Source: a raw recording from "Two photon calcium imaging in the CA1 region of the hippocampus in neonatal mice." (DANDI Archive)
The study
The authors image hippocampal CA1 by two-photon microscopy in unanaesthetised, head-fixed mouse pups aged 5 to 12 days, usually recording spontaneous movements at the same time. They ask how the activity of pyramidal cells and inhibitory interneurons relates to the pup's own movements, and whether this changes with age.

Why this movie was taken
It is one of many recordings in the collection, not chosen for what it shows, and may be uneventful. It shows the CA1 pyramidal cell layer of a postnatal day 12 GAD-Cre pup. GCaMP6s (grey, brighter when calcium rises) was delivered by virus at birth and is expressed in pyramidal cells and interneurons; the tdTomato channel marking interneurons is not shown, so cell types cannot be told apart by label. One panel, 388 by 390 pixels, nominally 1 µm each. It runs 0 to 59.43 s in 169 frames, about 0.35 s apart, each the average of 3 raw frames, so faster changes are blurred. No stimulus is given. Recorded movements: startles at 7.8, 23.5 and 58.8 s; a twitch at 20.2 s. The authors motion-corrected the data, but body movements can still shift the focal plane. Edges are trimmed, smoothing is light and contrast is fixed; bleaching is uncorrected.

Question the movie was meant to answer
Which cells, if any, change in brightness during the minute, and how does any change relate in time to the recorded movements?

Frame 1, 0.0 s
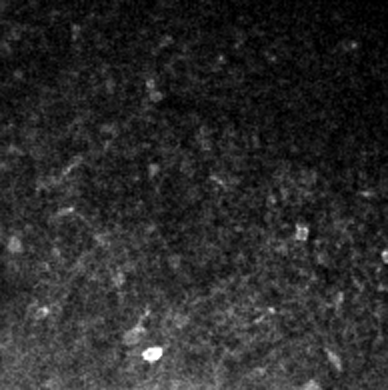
The CA1 pyramidal layer holds densely packed excitatory pyramidal cells mixed with sparser GABAergic interneurons, whose axons control when the pyramidal cells fire. Action potentials open voltage-gated calcium channels, and GCaMP6s turns that calcium entry into a brightening that outlasts the spikes by a second or more, so brief firing should survive the frame averaging. In younger pups, twitches and startles are known to feed sensory signals back to hippocampus and recruit CA1 cells; other work indicates that by the second postnatal week, as perisomatic inhibition matures, movement tends instead to be followed by reduced activity. This P12 recording can test that coupling with three startles and one twitch.

The network starts before any recorded movement, with most cells near resting calcium: many somata barely rise above the neuropil. One soma is far brighter than the rest, with a slightly dimmer centre that is probably its nucleus, from which GCaMP is usually excluded. Its dimmer neighbour sends out a short process, probably a proximal dendrite, and a few other small somata and neurite segments stand out. A single frame cannot separate ongoing firing from strong expression or poor cell health; only a rise or decay can. Neither brightness nor shape securely identifies interneurons here.

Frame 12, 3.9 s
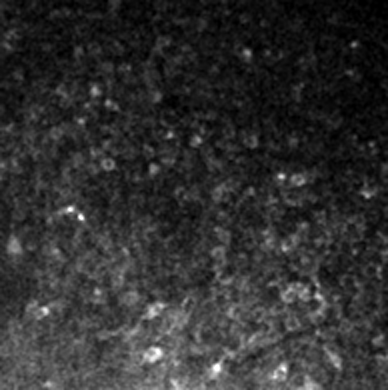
CA1 climbs out of a quiet state: over the first 4 s the clearly active cells rise from about five to nearly thirty, while two cells that were bright at the start go silent. The pup makes no recorded movement, so the rise is probably generated within the hippocampal network or driven by its inputs rather than by movement feedback, although movements before the recording are unknown. The brightest soma from the start fades over about 2 s to a modest ring around its nucleus. A smaller ring-shaped soma also dims until it is barely visible by 2.1 s. Both probably fired just before recording began, their calcium now being pumped out. The first cell's glow was therefore largely activity, not just strong expression.

Meanwhile other cells rise: a neurite segment peaks near 1.4 s and fades, a few ring-shaped somata light up at 2.5 to 3.2 s, and by 3.9 s a cluster of neighbouring somata and an arched neurite have brightened. The neuropil brightens with them, perhaps from many active axons and dendrites. The tissue barely shifts over this period, so focal drift is an unlikely cause.

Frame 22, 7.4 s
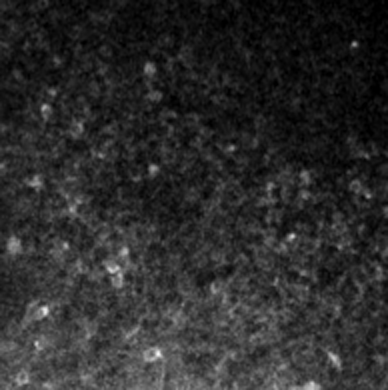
CA1 keeps working in sparse, rotating groups, but their number is shrinking: about thirty cells are active at 4.6 s and about half as many by 6.4 to 7.4 s, as the neuropil dims too. This decline begins about 3 s before the 7.8 s startle, so the network is already quietening without a recorded movement. The arched neurite and the cluster near it that were bright at 3.9 s decay over the next second or two, while different cells take over. A ring-shaped soma and a group of neighbours are bright by 4.6 s and largely faded by 5.7 to 6.4 s. Another soma, with a dimmer neighbour, jumps from near background to bright between 4.6 and 5.0 s, then dims within about a second. This sharp rise and slower fall suggests a brief burst followed by calcium clearance.

At 6.7 s a small soma brightens along with a thin process, probably a dendrite, and two adjacent ring-shaped somata are bright by 7.4 s. Neighbours lighting together may share input, though their cell types are unknown. Several other somata stay steady, so focal drift alone cannot explain the turnover; their steady glow may be strong expression or sustained calcium.

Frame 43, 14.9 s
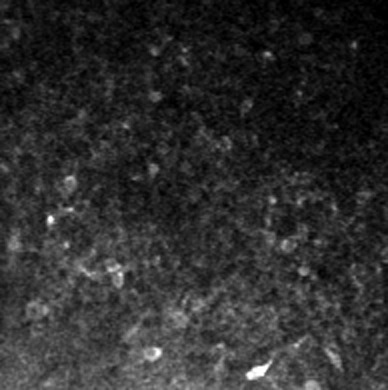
The 7.8 s startle is followed by a split response: about half a dozen cells take on a large calcium load while the rest of the layer falls nearly silent. A soma that was a modest ring just before the startle is bright by 8.1 s, within a frame of the movement, and soon hides its nucleus. It holds through about 11 s, then fades back to a ring by 13.4 to 14.9 s. A ring-shaped soma is lit by 8.5 s, brightest around 9.9 to 11.3 s, and dim by 13.4 s. These are the same two cells that were glowing as the recording opened, when the layer was similarly quiet. A nearby soma and its process, probably a dendrite, two somata to its left and a neurite also brighten between 8.1 and 9.9 s. Such plateaus suggest strong or repeated firing.

Outside this group, active cells number seven or fewer from 8.1 s and about two by 12.0 s, then recover to about twenty by 14.5 s. This fits inhibition, perhaps from interneurons among the bright cells, but the decline had begun before the startle, so one event cannot establish it. The startle shifts the tissue by only about half a micron, and steady somata stay visible. By 14.9 s an elongated soma and its process flare without a recorded movement, so strong firing does not require one.

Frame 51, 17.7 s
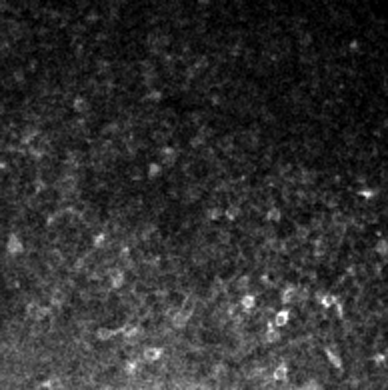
CA1 shifts from scattered, brief firing to a local burst of co-active cells, with no movement recorded since the startle about 10 s earlier. The elongated soma that flared at 14.9 s loses most of its signal by 16.3 s, as expected when firing stops and calcium is cleared. A few small somata are bright together at 15.9 s and mostly faded by 16.6 s, when the layer is relatively quiet.

A neighbourhood of ring-shaped somata then begins to brighten at 17.3 s, and several are clearly bright by 17.7 s. Their near-synchronous rise suggests shared excitatory input, perhaps an internally generated population event such as a sharp wave, though calcium imaging this slow cannot identify one. Steady somata elsewhere argue against a large focal shift. The burst precedes the 20.2 s twitch by over 2 s, so feedback from that twitch cannot have caused it.

One elongated cell brightens by 15.9 s and stays bright, suggesting longer firing than its neighbours.

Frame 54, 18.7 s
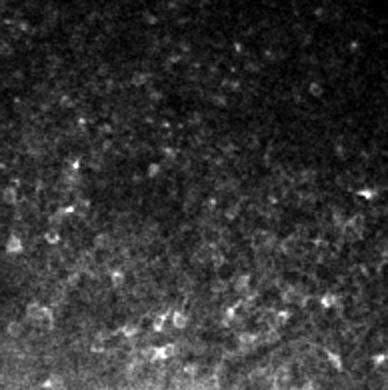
The burst grows as it passes from one set of CA1 cells to another: about 25 cells are active at 17.7 s and about 40 by 18.7 s, and the neuropil is brighter at 18.4 s than at any earlier moment. Of the ring-shaped somata that lit together at 17.7 s, one near the bottom of the field and another within the cluster lose most of their signal by 18.0 s, and the brightest fades more gradually. Meanwhile a neighbouring soma is bright by 18.0 s, and two more, each with a process that is probably a proximal dendrite, by 18.4 s. A distant ring-shaped cell also joins at 18.4 s, and another soma and several small points by 18.7 s. Such staggered recruitment could reflect spreading excitation or successive groups driven by changing inputs.

The tissue barely shifts during these frames, so the recruitment is unlikely to come from lateral motion, though a slight focal change could still sharpen the fastest losses. The changes precede the 20.2 s twitch, so that twitch cannot have triggered them.

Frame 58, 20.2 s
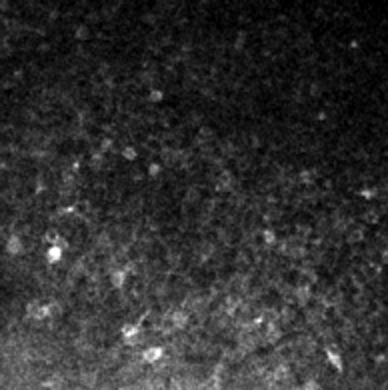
The burst winds down just before the twitch, though CA1 does not fall silent: active cells drop from about forty at 18.7 s to about twenty by 19.5 to 20.2 s. Most somata that lit together by 18.7 s, including the pair with proximal dendrites and the ring-shaped cell beside them, dim over the next second, consistent with firing stopping and calcium being cleared. Single cells still join: a mid-layer ring-shaped soma and one at the lower edge light by 19.1 s and fade by 19.8 to 20.2 s.

The strongest new signal is a soma that goes from background at 19.5 s to intensely bright at 19.8 s and stays so at 20.2 s, probably a burst of spikes. The lower-layer soma with a process that brightened after the first startle also begins to rise at 19.8 s and is brighter at 20.2 s. Both rise about one frame before the recorded twitch, so twitch feedback is an unlikely trigger, though frame averaging limits that timing. A signal that leads the movement, or one that drives both, would fit better. The twitch's aftermath is still to come.

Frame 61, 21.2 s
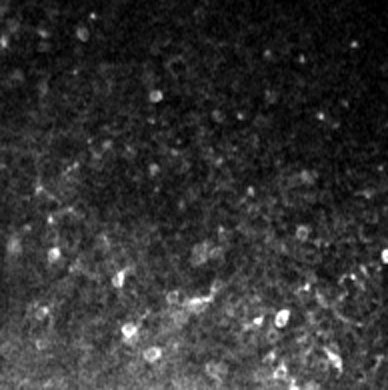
CA1 becomes more active in the second after the twitch, with active cells roughly doubling to about forty, and some of those that answered the first startle take part. The lower-layer soma with a proximal process, already rising before the twitch, is intensely bright by 20.5 s; the soma to its upper left follows, and a neurite, probably a dendrite, rises from 20.5 s and is strong by 20.9 s. All three brightened after the 7.8 s startle. The right-hand ring-shaped soma joins more weakly. A soma lower in the layer and a ring-shaped soma beside the elongated cell also light; that ring fades by 21.2 s, while the elongated cell gains signal. A soma at the field's edge is intensely bright by 20.9 s. A ring-shaped soma in the cluster that burst at 17.7 s begins to rise at 20.9 s and is very bright at 21.2 s, probably a second burst.

This could be sensory feedback from the twitch, but several cells led it and ongoing activity could explain others. Many fine processes and small spots sharpen, yet the tissue shows no lateral shift, so much of the gain is probably firing. So far the surrounding layer has grown more active, not quieter.

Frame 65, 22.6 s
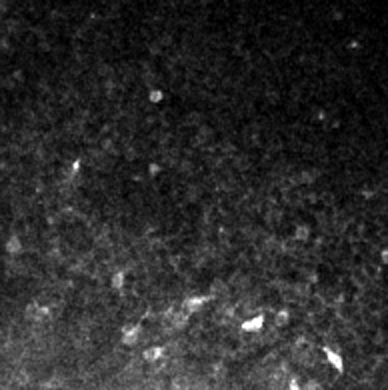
CA1 falls largely quiet within about 1.5 s of its post-twitch peak: active cells drop from about forty at 21.2 s to about eight at 22.6 s, and the neuropil dims. The brightest ring-shaped soma at 21.2 s loses most of its signal by 22.6 s, and the soma with the proximal dendrite and the cell at the field's edge also dim, a pace that fits calcium clearance after firing stops. Against this decline, one upper-layer soma that rose with the twitch peaks near 22.3 s, and the elongated cell in the lower layer stays bright, probably from continued firing.

A cell that was only a small spot beside the fading ring brightens from 21.9 s and fills an elongated soma by 22.3 s, probably from repeated spiking. A small cell with a short process also brightens from 21.9 s. Both rise well before the 23.5 s startle, so feedback from it cannot be the cause.

The first startle was likewise followed by a few bright cells and a quiet layer. Delayed inhibition could explain both, but so could a burst simply ending; the tissue does not shift laterally here.

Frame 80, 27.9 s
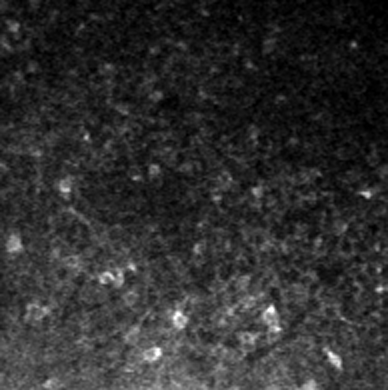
Activity around the 23.5 s startle passes from a local burst through a few movement-locked cells to a quiet layer, then to renewed firing. The elongated soma bright at 22.6 s is joined by immediate neighbours from 23.0 s, before the startle, so movement feedback is an unlikely trigger. By 24.4 s most of that cluster has dimmed. The startle displaces the tissue by about a micron at 23.7 s, and then the right-hand ring-shaped soma that held a plateau after the first startle lights again, strongest around 24.8 s and faded by 26.9 s. A lower-left soma is bright by 24.4 s and one between them by 25.5 s; both also answered the first startle. A neighbour of the latter flares at 26.2 s. The cell with the dendrite, bright after the earlier startle and twitch, barely responds this time, so membership varies.

The rest of the layer falls to about three active cells by 26.9 s, about 3 s after the startle. Some of the same cells have now brightened after each movement, with a lull following, which fits movement-linked inhibition, although the layer was already quiet before this startle.

By 27.9 s a new ring-shaped soma and a separate pair are bright, and small somata and processes emerge across the field as the long-bright elongated cell dims, probably from fresh network firing.

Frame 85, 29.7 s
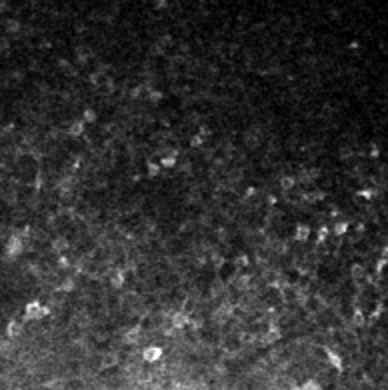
CA1 hands activity to new small groups 4 to 6 s after the startle, with no further movement recorded, so this turnover is probably driven from within the network. The separate pair lit at 27.9 s loses most of its signal by 28.7 s, and the new ring-shaped soma fades more gradually through 29.4 s, as expected when firing stops and calcium is cleared.

Two adjacent somata in the upper mid-layer and two in the right of the layer brighten at 28.7 s. The brighter right-hand cell peaks around 29.0 to 29.4 s, a ring-shaped soma farther along the same row joins at 29.4 s, and the cell between them is bright only at 29.7 s. That order skips a neighbour, so shared or shifting input seems likelier than simple cell-to-cell spread. Other pairs in the upper layer also light in sequence, and a lower-left group brightens at 29.7 s.

The long-bright elongated cell holds steady, so gross focal shift is unlikely, though fine-process changes remain ambiguous.

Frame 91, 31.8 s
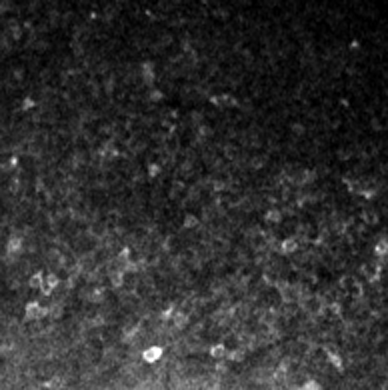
CA1 slows only partly and then recruits a fresh set of cells, with no movement recorded for more than 6 s. The row of three right-hand somata fades together from 29.7 s and is barely visible by 30.8 s, consistent with firing stopping and calcium being cleared. Pairs in the upper mid-layer also dim. About a dozen cells remain active at 30.4 to 31.1 s, and the neuropil stays nearly as bright as before, so this dip is much shallower than the near-silence 2 to 4 s after the earlier startles. It shows that firing can ease without a movement just before it, but it does not match those deeper lulls.

Recovery is staggered. A soma near the bottom of the layer is bright by 31.5 s and peaks at 31.8 s; two ring-shaped somata on the right and an adjacent pair at lower left are clear at 31.5 s, and more cells in the upper layer and at the right edge by 31.8 s, when about 26 cells are active. Most differ from those lit at 29.7 s, probably because internal inputs are changing. One lower-left soma and the elongated cell stay visible throughout, and the tissue shows little shift.

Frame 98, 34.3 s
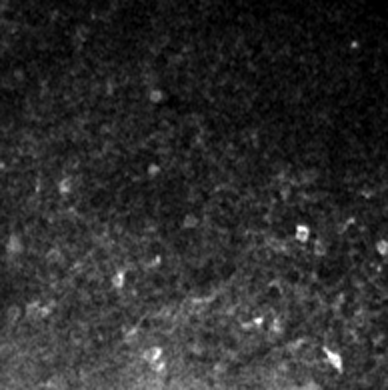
Some of the cells that brightened after the startles fire again about 10 s after the last one, although no movement is recorded. Two somata in the upper layer light together at 32.2 s, stay bright at 32.5 s and are largely faded by 33.3 s, a time course that fits brief firing and calcium clearance. The bottom soma, at its peak at 31.8 s, dims steadily over the next 2 s, and a small neighbour brightens at 34.0 s.

The right-hand ring-shaped soma that lit after both startles is faint at 33.3 s and intensely bright by 34.3 s, probably from a spike burst. The soma to the left that answered with it rises too, a neurite between them brightens modestly, and the elongated cell gains signal. A small soma with a short process flares at 33.6 s and a left-hand soma joins at 34.0 s, while fewer cells are active elsewhere.

The tissue shifts by about 0.75 µm at 33.3 to 33.6 s, in the same direction as during the startles. A small unlisted body movement could therefore have preceded this response, so purely internal drive cannot be assumed. The shift lasts under a second and the ring stays bright longer, so displacement alone is a poor explanation.

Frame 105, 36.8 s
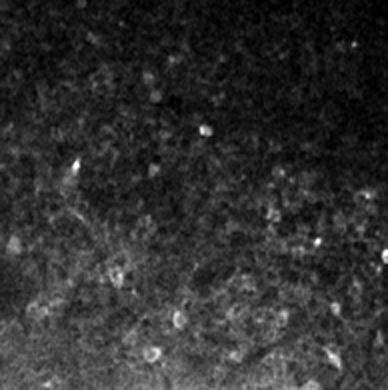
CA1 goes quiet as its brief responders fade and then restarts in steps, 12 to 13 s after the last startle. The ring-shaped soma that flared at 34.3 s stays bright through 35.0 s, dims at 35.4 s and is only a faint ring by 36.1 s, fitting a spike burst followed by calcium clearance. The small soma with a short process fades too, and only about seven other cells are active at 35.4 s. The order, with this soma and its partners bright first and the layer quiet next, resembles what followed the startles, though the dip is shallower. It could reflect inhibition recruited with those cells, or simply a pause.

By 36.1 s several widely separated cells have lit, including a mid-upper soma and a narrow, bright soma or process on the left that both hold through 36.8 s, while another upper soma is already fading. A lower ring-shaped soma joins at 36.4 s, then three cells on the right at 36.8 s. No movement is recorded and the tissue is steady during this restart, so internal drive is likely. The cells' spread suggests shared input or independent firing rather than local spread.

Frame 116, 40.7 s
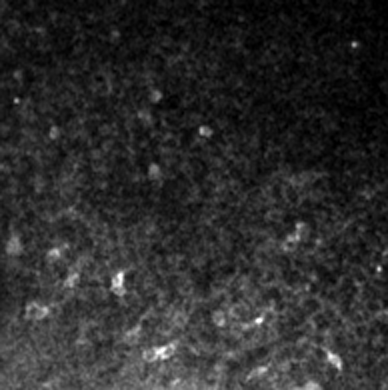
CA1 moves from the scattered firing at 36.8 s through a subdued phase into a new, mainly lower-layer group, 13 to 17 s after the last startle and without recorded movement. This supports internally driven turnover, with cells differing in how long they fire. The narrow left-hand soma or process fades by 38.9 s, while a small bright cell on the right strengthens at 37.5 s and is nearly gone only by 40.0 to 40.7 s, so it probably kept spiking for longer. A lower-right soma flares at 38.2 s and fades within about a second.

Few cells are intensely bright by 39.3 s. A lower-left soma then brightens at 40.0 s and further by 40.7 s, suggesting continued spiking, as a right-hand group lights up. Next to a persistently lit ring-shaped soma, a neighbour brightens at 39.3 s, fades, and is brighter at 40.7 s, perhaps from repeated bursts.

The mid-upper soma dims and returns, which could be renewed firing or a small focal shift; the steady elongated cell argues against gross focal loss.

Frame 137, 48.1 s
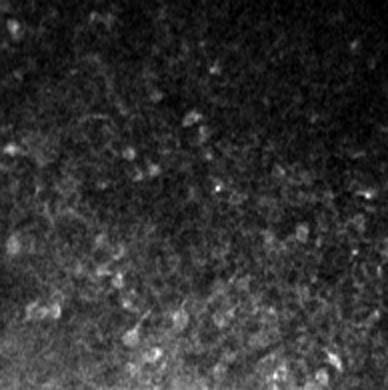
CA1 repeats its sequence of a few strong cells followed by a quiet layer, 17 to 25 s after the last startle. Between 44.2 and 44.6 s the lower-layer soma and proximal dendrite that brightened after the first startle and around the twitch become intensely bright and stay so through 46.7 s, probably from sustained or repeated spiking, with spikes invading the dendrite and opening calcium channels there. The bottom soma brightens at 44.6 s. The right-hand ring-shaped soma joins from 44.6 s, peaks around 45.3 s and is only a faint ring by 46.7 s. A neighbouring ring-shaped soma lit at 44.6 s has faded by 45.6 s.

Elsewhere only three or four cells are active at 46.0 to 46.7 s, almost as few as after the startles, and the neuropil is dim. No movement is recorded, but the tissue shifts by about 0.6 µm at 44.2 to 44.6 s, as it does during startles, so a small unlisted movement is possible. The layer was already sparse beforehand, so the bright cells need not have caused the lull.

From 47.4 s activity rebounds to about 25 cells by 48.1 s as many somata and fine processes emerge, especially in the upper layer. One steady upper soma is brighter then, not dimmer, so this is probably a network event, though a slight shift may contribute.

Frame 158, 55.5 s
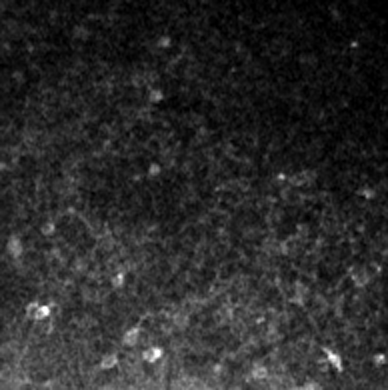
CA1 goes through two more rounds of distributed firing, 25 to 32 s after the last startle and with no movement recorded, and the second ends in another lull. The many upper-layer somata lit at 48.1 s are mostly gone by 49.5 s, which fits a brief event ending.

At 50.6 s widely separated cells are bright together: a mid-upper soma, a ring-shaped soma in the lower layer and a pair toward the right edge. The ring-shaped soma is lost in the neuropil by 51.6 s and the others dim, suggesting short bursts followed by calcium clearance. Their spacing favours shared input or coincidence over local spread.

A second, mainly lower-layer group is bright at 54.1 to 54.5 s, including two left-hand somata and one on the right. Several cells that brightened after the startles return with it: the neurite and bottom soma, a lower-left soma, and, more weakly, the soma with the proximal dendrite. Most dim by 55.5 s, but the lower-left and bottom somata stay bright, probably through continued spiking, while active cells elsewhere fall from about twenty to seven. That is again a few sustained cells during a quiet layer. The tissue shifts by only about 0.3 µm near 54.1 s, weaker evidence for an unlisted movement.

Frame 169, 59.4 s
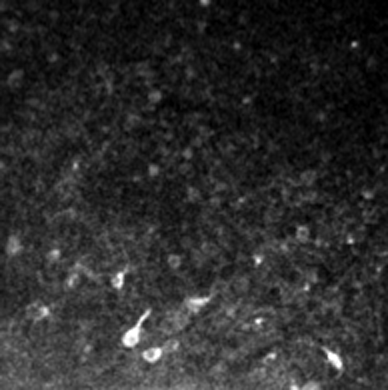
CA1 is already recruiting new cells as the 58.8 s startle arrives, and then several cells that brightened after earlier movements light again. A neighbouring pair in the lower right layer fires in sequence, one cell brightest at 56.2 s and the other at 57.0 s; both fade by 58.0 s, and a left-hand soma lights at 57.7 s.

The strongest response is in the lower-layer soma with a proximal dendrite. It is faint through 58.4 s, intensely bright by 58.7 s and still so at 59.4 s, suggesting a spike burst that also loads the dendrite with calcium. The neurite up and to its right brightens alongside it from 58.4 s. The soma to its upper left rises at 59.1 s and the right-hand ring-shaped soma by 59.4 s; the bottom soma had begun to rise at 58.4 s, slightly before the startle. The largest rise comes too close to the movement for frame averaging to separate cause from consequence. The tissue shifts by about 0.6 µm at 58.7 to 59.1 s, which alone poorly explains so large and sustained a gain.

The recording ends before a delayed lull could appear. Overall, subsets of one small group brighten around every recorded movement, but they also do so without one, so the minute suggests coupling without proving it.

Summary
CA1 pyramidal cells and interneurons share this layer; firing lets calcium in, GCaMP6s brightens, and the signal fades as calcium is cleared. The layer is quiet at 0 s except for a few cells, one glowing strongly, and fills to about thirty active cells by 3.9 s. Activity is already easing when the 7.8 s startle comes. About half a dozen cells then hold plateaus while the rest falls to about two active cells by 12.0 s. A cluster lights at 17.3 to 17.7 s and grows to about forty cells by 18.7 s. A second peak follows the 20.2 s twitch and drops to about eight cells by 22.6 s. A local burst precedes the 23.5 s startle, which is followed by a few bright cells and near-silence at 26.9 s. From 27.9 to 58 s groups keep turning over, and cells from the startle-responsive group fire again at 34 to 35, 44.6 to 46 and 54 to 55 s, each time followed by a lull. Several light once more around the 58.8 s startle.

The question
The movie answers partly. Most bright cells change in short, scattered bursts unrelated to the listed movements. A small group behaves differently: a bottom soma, a right-hand ring-shaped soma, a soma with a dendrite, two left-hand somata and a neurite. Different subsets of it brighten within about 1.5 s around all four movements, and the other cells then become sparse, 2 to 4 s after the three movements that can be followed. Across the minute, the neuropil tends to be dimmest about 1.5 s after the group is brightest. This fits movement-recruited cells that inhibit the layer, but does not prove it. Activity was already falling before two of the startles, some cells rose about a frame before the twitch, and the last rise is too close to its startle to order. The same sequence also occurs three times with no recorded movement. At 33.3 and 44.2 s, just before two of these, the tissue shifts by 0.6 to 0.8 µm, much as in startles, so small unlisted movements may be involved; the shift at 54.1 s is weaker. Four movements and unlabelled cell types prevent a firm conclusion.

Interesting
First, the dendrite-bearing soma is faint at 0.0 and 27.9 s, but soma and proximal dendrite are brilliant together at 44.6 and 59.4 s. Spikes probably back-propagate and open dendritic calcium channels. I am fairly sure the cell was active, less sure of the mechanism; faster imaging with a patch recording could test it.

Second, the recurring group is active when most of the layer is silent, and its plateaus outlast the usual brief bursts. A P11 recording from the same collection shows the same pattern: after its startle a few cells glow for seconds while the active count falls from about thirty to under five. These cells could be interneurons, whose calcium dynamics differ from those of pyramidal cells (PMC7438055), holding down the layer. Confidence is moderate for the pattern, low for cell type and cause; the tdTomato channel, and silencing those cells during movements, would test it.

Third, neighbouring somata light almost together at 17.7 s without a recorded movement or a tissue shift. They may form an early assembly sharing input, perhaps during a sharp wave. Confidence is moderate for co-activity, low for cause; longer recordings tested against time-shuffled traces, with simultaneous field-potential recording, could decide.

